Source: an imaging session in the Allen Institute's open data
# Inhibitory neurons of visual cortex before and after a mouse gives up

Twenty-seven minutes into an hour of watching for changes in a stream of pictures, this mouse stopped working. It went on running, and the pictures went on flashing, but it never earned another drop of water. That left 611 inhibitory neurons in its primary visual cortex facing the same stimuli with and without a task.

After the mouse quit, the cells still told the pictures apart and still marked each change. But a ramp of activity with which some of them led into each picture fell by half. Then, more than ten minutes later, as the mouse began to take its first long rests, the calcium signal of nearly the whole population began to climb until it had almost doubled. That rise was far larger than anything the task did to these cells, and its cause is unknown. One arrangement held at both ends of the hour: the familiar pictures held down most of the cells in the upper 200 µm and fewer of those below.

## The cells and the task

Cortical inhibitory neurons fall into a few families, known from other work. Parvalbumin (PV) cells inhibit the bodies of excitatory neurons and closely follow local excitation. Somatostatin (SST) cells inhibit their dendrites. VIP cells, concentrated in the upper layers, mainly inhibit SST cells and so can release excitatory neurons from inhibition. Neurogliaform cells, common in layer 1, spread slow inhibition over the topmost dendrites. Even fine subtypes differ in how they follow brain state (Bugeon et al., 2022, Nature).

In this four-month-old male, the calcium indicator jGCaMP8s was targeted to all inhibitory families at once, so any family name attached to a cell below is an inference. A two-photon microscope sampled eight planes, each 400 µm wide, about nine times a second. They lay 40 to 308 µm deep, from layer 1 to roughly the bottom of layer 2/3. Fluorescence stands in for firing. Unless stated otherwise, percentage changes refer to a cell's average fluorescence while the mouse worked.

The mouse was at a late stage of training. One of eight natural pictures flashed for a quarter of a second every three quarters of a second, and licking when the picture changed earned water. Five minutes of plain grey came before and after the task, and a short film, repeated ten times, ended the session.

In the first 26 minutes the mouse caught 75 of 109 changes and licked falsely at 14% of the repeats on which a change could have come. It then missed all 199 remaining changes. It had received 0.55 ml of water and may simply have had enough. It was plainly awake: in the ten minutes after quitting it ran 95% of the time, at an average of 22 cm/s against 30 cm/s before.

## 1. The calcium signal nearly doubles, long after the mouse quits

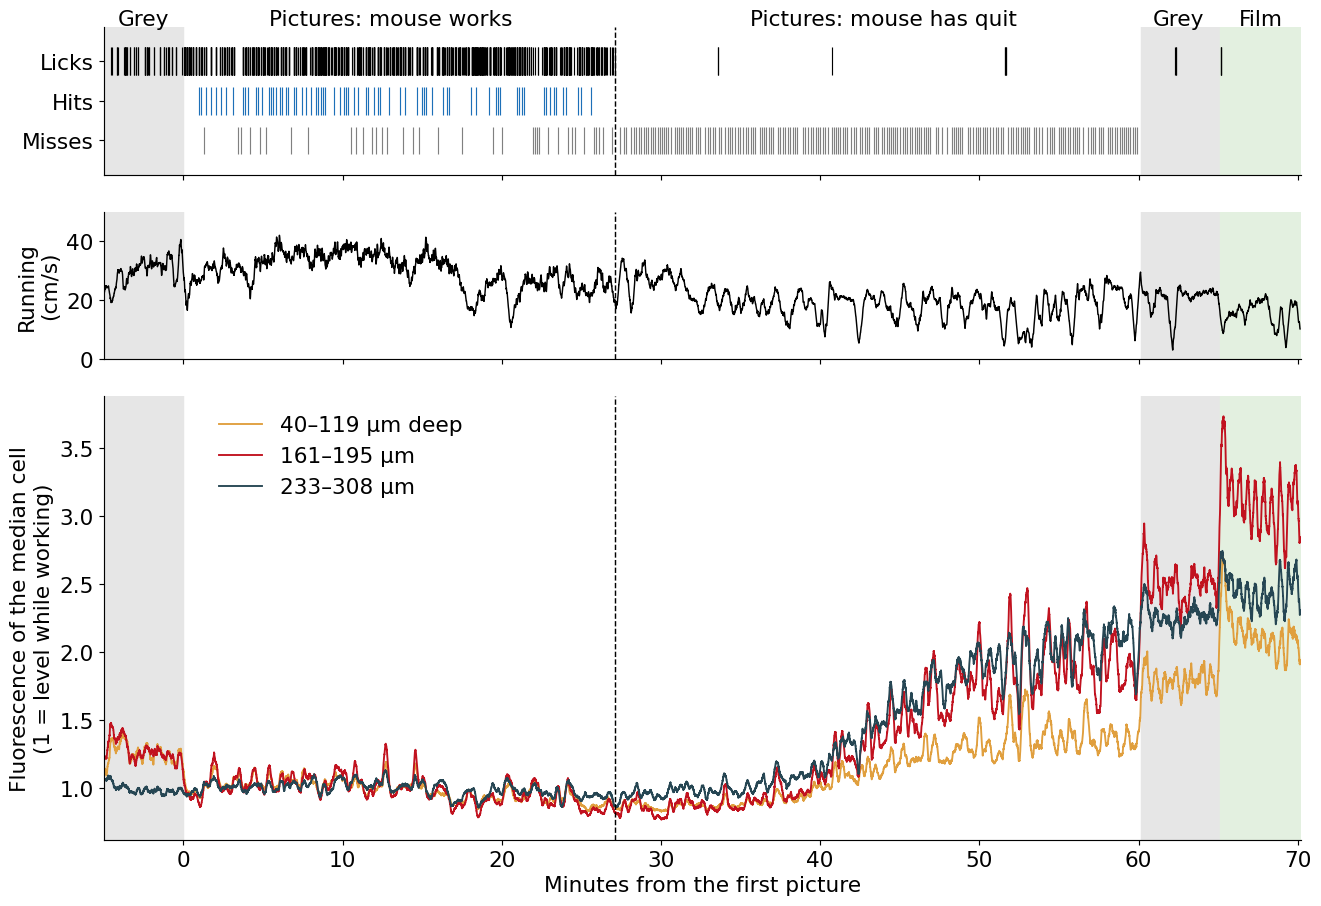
The dashed line marks the end of regular licking. The cells barely registered it: the median cell was 8% dimmer afterwards, but it was already 6% down in the last ten minutes of work. Around minute 38 to 40 they began to brighten, and they were halfway up by minute 44. In the last ten minutes of the task the median cell was 1.9 times as bright as in the ten minutes after quitting. Of all cells, 91% had gained more than a fifth and 43% had more than doubled. The rise was 1.5-fold at 40 µm, peaked at 2.3-fold at 233 µm and was 1.9-fold at 308 µm. The cells also swelled and faded together more. The typical correlation between two of them went from 0.18 to 0.33, though it fell back to 0.16 on the final grey screen.

Running does not explain the rise, which was still 1.9-fold at matched speeds. Nor does it need the pictures, since the final grey screen gave 1.9 times the signal of the first. The focus moved by less than 4 µm. A change in the optics should have brightened neighbouring cells alike, yet the middle 90% of cells ranged from 1.1-fold to 3.2-fold, and cells within 30 µm of each other typically differed in their rise by 27%. The surrounding mesh of inhibitory fibres also brightened, about 1.5-fold, so an optical contribution cannot be excluded.

Most of the rise is probably a real increase in calcium, for which there are two plausible causes. One is a slow change of internal state, as a sated animal settles into a different balance of neuromodulators. Behaviour did shift at that time. The mouse never rested for more than three seconds until minute 38, and then did so 25 times before the pictures ended. The other is the experiment itself. Imaging lasers warm the brain, and a change of one degree can alter firing (discussed in Brooks et al., 2024, Neurophotonics), although the rise appeared only after more than 40 minutes of steady illumination. This session cannot choose between the two. It does show that a simple comparison of the working and idle halves would have credited quitting with a rise that began over ten minutes later.

## 2. Familiar pictures suppress the upper 200 µm most

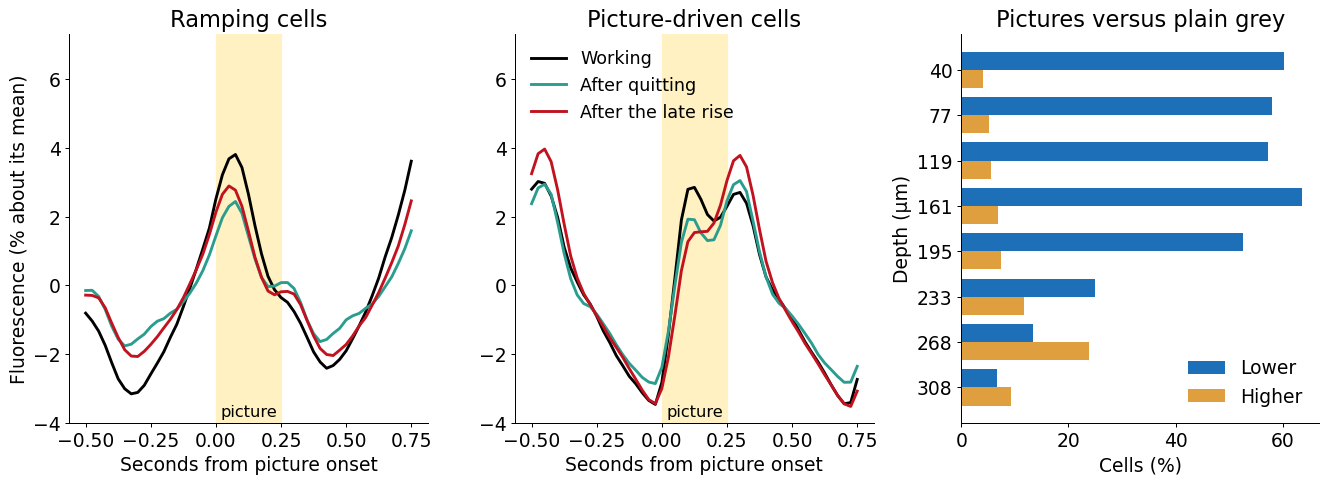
For many of these neurons a blank screen was a better stimulus than the task. In 267 cells (44%), fluorescence was at least a tenth lower during the pictures than during the adjoining grey, both when the pictures began and when they ended an hour later. Only 54 cells (9%) did the reverse. The typical suppressed cell ran 27% below its grey-screen level at the start and 37% below it at the end.

The right-hand panel shows how strongly this depended on depth. In each of the five planes from 40 to 195 µm, between 52% and 64% of cells were suppressed at both ends of the hour. The share fell to 25% at 233 µm, 13% at 268 µm and 7% at 308 µm. Layer 2/3 is often treated as one unit, but its upper and lower inhibitory neurons answered the same pictures differently.

Suppression reached deeper by the end. Taking each end alone, it grew from 15% to 48% of cells in the lower three planes, and from 65% to 76% in the upper five. Yet the cells kept their order. The strength of suppression at the two ends correlated at 0.83 across cells, although the mouse was working at one end and idle at the other. Running cannot account for the suppression, because the mouse ran slightly slower with pictures than with grey at the start, and slightly faster at the end.

Other work has shown that VIP cells are suppressed by familiar pictures in this task (Garrett et al., 2020, eLife) and by high-contrast gratings, and that VIP and SST cells inhibit each other (Millman et al., 2020, eLife). A plausible guess is that the pictures recruit SST cells, which hold down VIP and layer 1 cells. The change with depth would then reflect a changing mixture of families, with more visually driven PV and SST cells lower down.

## 3. A third of the cells ramp up before each picture, and the ramp halves as the mouse quits

The population also divided each flash cycle between two groups, which graded into one another (left and middle panels above). In 187 cells (31%), fluorescence started to climb about 0.3 s before a picture, peaked within a tenth of a second of its arrival, and fell while it was still on the screen. Another 251 cells (41%) faded during the gap and rose with the picture, on average with one peak at its appearance and another just after its removal. These picture-driven cells made up 34% of the upper five planes and 55% of the lower three. The fibres around them also brighten with each picture, and discounting that glow more strictly leaves 100 to 160 driven cells, but just as many ramping ones.

The ramping cells overlapped heavily with the suppressed ones: 68% of them were held down by the picture stream, against 19% of the driven cells. Not all visual input had that effect. Near the end of the session the pictures kept the ramping cells 32% below their grey-screen level, while the film left them only 4% below it.

While the mouse worked, the ramp added 3.5% to these cells' current fluorescence over a fifth of a second. It dropped around minute 24, as the hits petered out, and after quitting it added 1.6%. The cells' overall level also fell by 15%, against 3% for the driven cells, but mostly while the mouse was still working. The legs showed a parallel change. The working mouse sped up in each gap and checked its stride at each picture, a swing of 7 cm/s that shrank to 2 cm/s after quitting. But the ramp was more than a copy of running. It halved at matched speeds too, from 3.5% to 1.8%, and late in the session it was present, at 1% to 1.5%, while the mouse stood still.

Such ramps are known in VIP cells (Garrett et al., 2020), and it is tempting to read them as expectation of reward. That is unlikely to be the whole story. During the unexplained late rise the ramp recovered to 2.4%, and to 3.0% at the matched running speed, although the mouse was still ignoring every change. A simpler guess is that these cells receive a steady drive that depends on the animal's state. Each picture interrupts it, and the ramp is the recovery, steeper when the drive is stronger. After the very last picture the cells took nearly two seconds to begin climbing, longer than that account predicts, but this was a single event and the mouse happened to halt during it.

## 4. The cells signal a change whether or not the mouse answers it

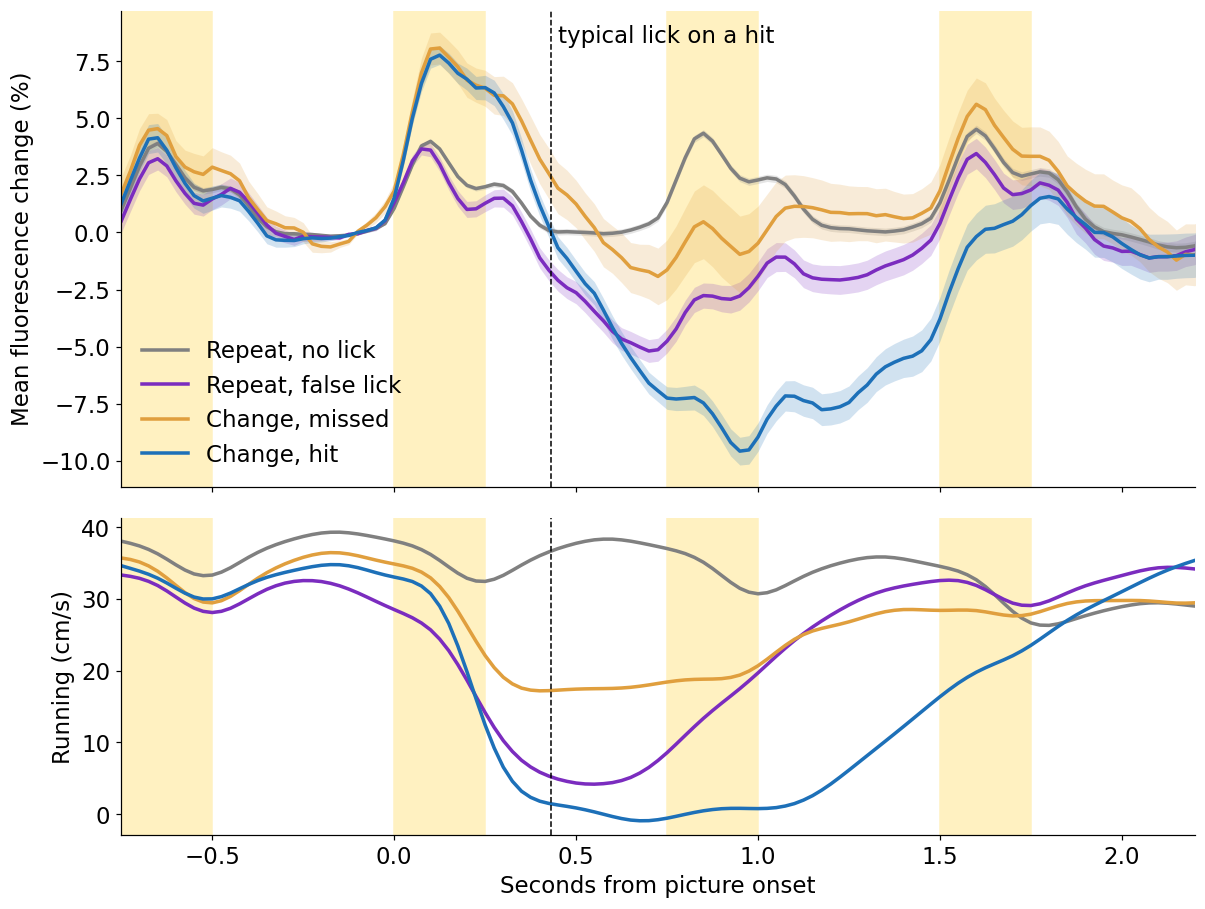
The yellow bands mark the pictures. In its first quarter of a second, a changed picture raised the population's fluorescence by 7.2%, against 2.9% for the same picture when repeated. The extra response was reliable in 289 cells (47%), and only two responded less. It was present at every depth and in the surrounding fibres, and discounting those more strictly leaves 110 to 150 cells.

This signal did not settle what the mouse did. It measured 7.1% on hits and 7.2% on misses, and the pattern across all cells could not tell the two apart in that period. False licks came with no trace of it: the response was 2.3%, against 3.0% for repeats that the mouse let pass. It also survived quitting. The response to a change fell to 4.6%, but the response to repeats fell with it. Changes evoked 2.4 times the repeat response during work, 2.2 times after quitting and 2.8 times after the late rise.

One picture illustrates the point. The mouse caught only 3 of 15 changes to it, against 72 of 94 changes to the other seven. Yet the cells marked its arrival normally. It evoked 9.1% as a change, about five percentage points more than as a repeat, where the other pictures gained two to six.

Many misses were probably not failures to see. On 21 of 31 misses made while running, the mouse braked to less than half its speed, which it did on only 14% of ignored repeats. The change signal most likely arises because the inputs serving the repeated picture have adapted and a new picture arrives through fresh ones. Whether that leads to a lick seems to be decided elsewhere, or by cells not recorded here.

## 5. The legs announce a lick before the inhibitory cells do

On a hit, the mouse had halved its speed by about 0.23 s after the change, and its tongue reached the spout at 0.43 s. The action was therefore under way a fifth of a second before the lick.

False licks reveal what precedes an action when nothing has changed on the screen. On a scale where 0.5 is chance and 1 is perfect, the cells' activity in the three quarters of a second before the picture predicted a false lick with a score of 0.49. From 0.15 to 0.35 s after the picture appeared, still ahead of the tongue, they scored 0.78. That looks like a decision signal, but running speed alone scored 0.89 by then, and had already scored 0.63 before the picture appeared. At no point did the cells beat the running wheel. The early sign of a lick in this circuit is most simply an echo of braking.

## 6. Stopping pulls the network down, fastest in the working mouse

After a hit, 471 cells (77%) dropped below their earlier level, typically by 10%. The trough came 0.95 s after the change, while the mouse stood and drank. Ramping cells fell further than driven cells, 12% against 7%.

Water was not required. The population fell by 8% at stops that ended in reward and by 4% at the shorter stops with an unrewarded lick. Licking may not be required either, since it also fell by about 4% at the 14 stops that the working mouse made without licking. Yet 50 brief stops in the twelve minutes after quitting produced no dip on average. Those stops were gentler and began from a lower speed, 23 against about 32 cm/s, which explains part of the contrast: the more abrupt ones gave a dip of 1% to 2%.

The idle mouse's cells did fall when it stayed still. In 24 long rests from minute 38 onward, the population sank slowly, and after two to three seconds it was 13% below its level before the stop. Nine cells in ten took part.

Locomotion is known to raise the activity of VIP, SST and PV cells in a way that depends on context (Pakan et al., 2016, eLife). A reasonable guess is that running carries a drive, perhaps cholinergic, which fades over seconds when the mouse rests. The quicker dip during work may come from the sharp, deliberate braking with which the mouse answered a picture.

Thirty-four cells went the other way and rose after hits. Fifteen of them lay in the shallowest plane, in layer 1, where they made up 21% of cells, against 4% elsewhere. They rose after stops without reward too, so they are unlikely to be reward cells. Their number is uncertain, because only five, all in the top two planes, rose enough to stand out without allowing for the dimming fibres around them.

## 7. A hundred inhibitory cells identify a repeated picture, in every state

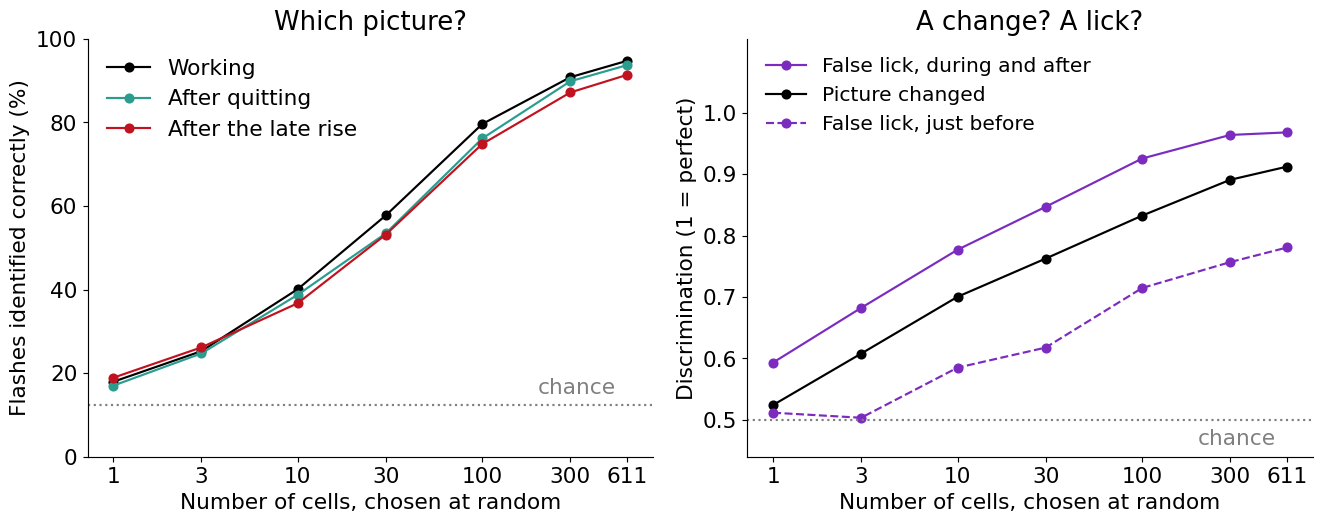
A single cell said little about which picture was showing. On repeated flashes set aside for testing, it identified the picture 18% of the time, where guessing gives 12.5%. Ten random cells reached 40%, thirty reached 58%, a hundred reached 80% and all 611 reached 95%. Thirty driven cells did better than thirty ramping cells, 64% against 52%, but the ramping cells clearly carried more than a timing signal.

Much of this information lay in a level of activity that each picture sustained across its repeats. The jump at each flash alone gave only 64% with all cells, while activity in the grey gap, 0.3 to 0.5 s after the picture had vanished, gave 87%. That level lagged behind the screen. On the first flash after a change it still pointed to the old picture 75% of the time, and it took until the third flash to be right nine times in ten. The jump at the first flash, however, already identified the new picture 80% of the time. Calcium outlasts firing, so the lag need not be a memory.

The code hardly depended on state. The full population scored 94% after quitting and 91% after the late rise, and the patterns from the first 38 minutes still identified 88% of flashes in the last ten. Nearly doubling the signal neither sharpened the code nor rewrote it. Inhibitory neurons are thought to pool input from many nearby excitatory cells, and small, fixed biases in that pooling would give this sort of weak but stable preference.

Other events took similar numbers of cells. Telling a change from a repeat scored 0.70 with ten cells, 0.83 with a hundred and 0.91 with all of them. The mouse's own action was easier to read once it was under way than in the moment just before the lick (solid and dashed purple lines): ten cells then scored 0.78 for a false lick and a hundred scored 0.93.

## What this circuit appears to do

In this one mouse, inhibition in upper visual cortex had a fixed part and a movable part. Which cells the pictures suppressed most, the pattern that each picture evoked and the extra response to a change all lasted from the start of the hour to its end. The overall level, the ramp before each picture and the dip at brief stops changed, although with a single episode of quitting the animal's state cannot be fully separated from the passage of time. The fixed part probably reflects local wiring and adaptation, and the movable part may reflect a drive arriving from outside. Neither gave earlier warning of a lick than the legs did.

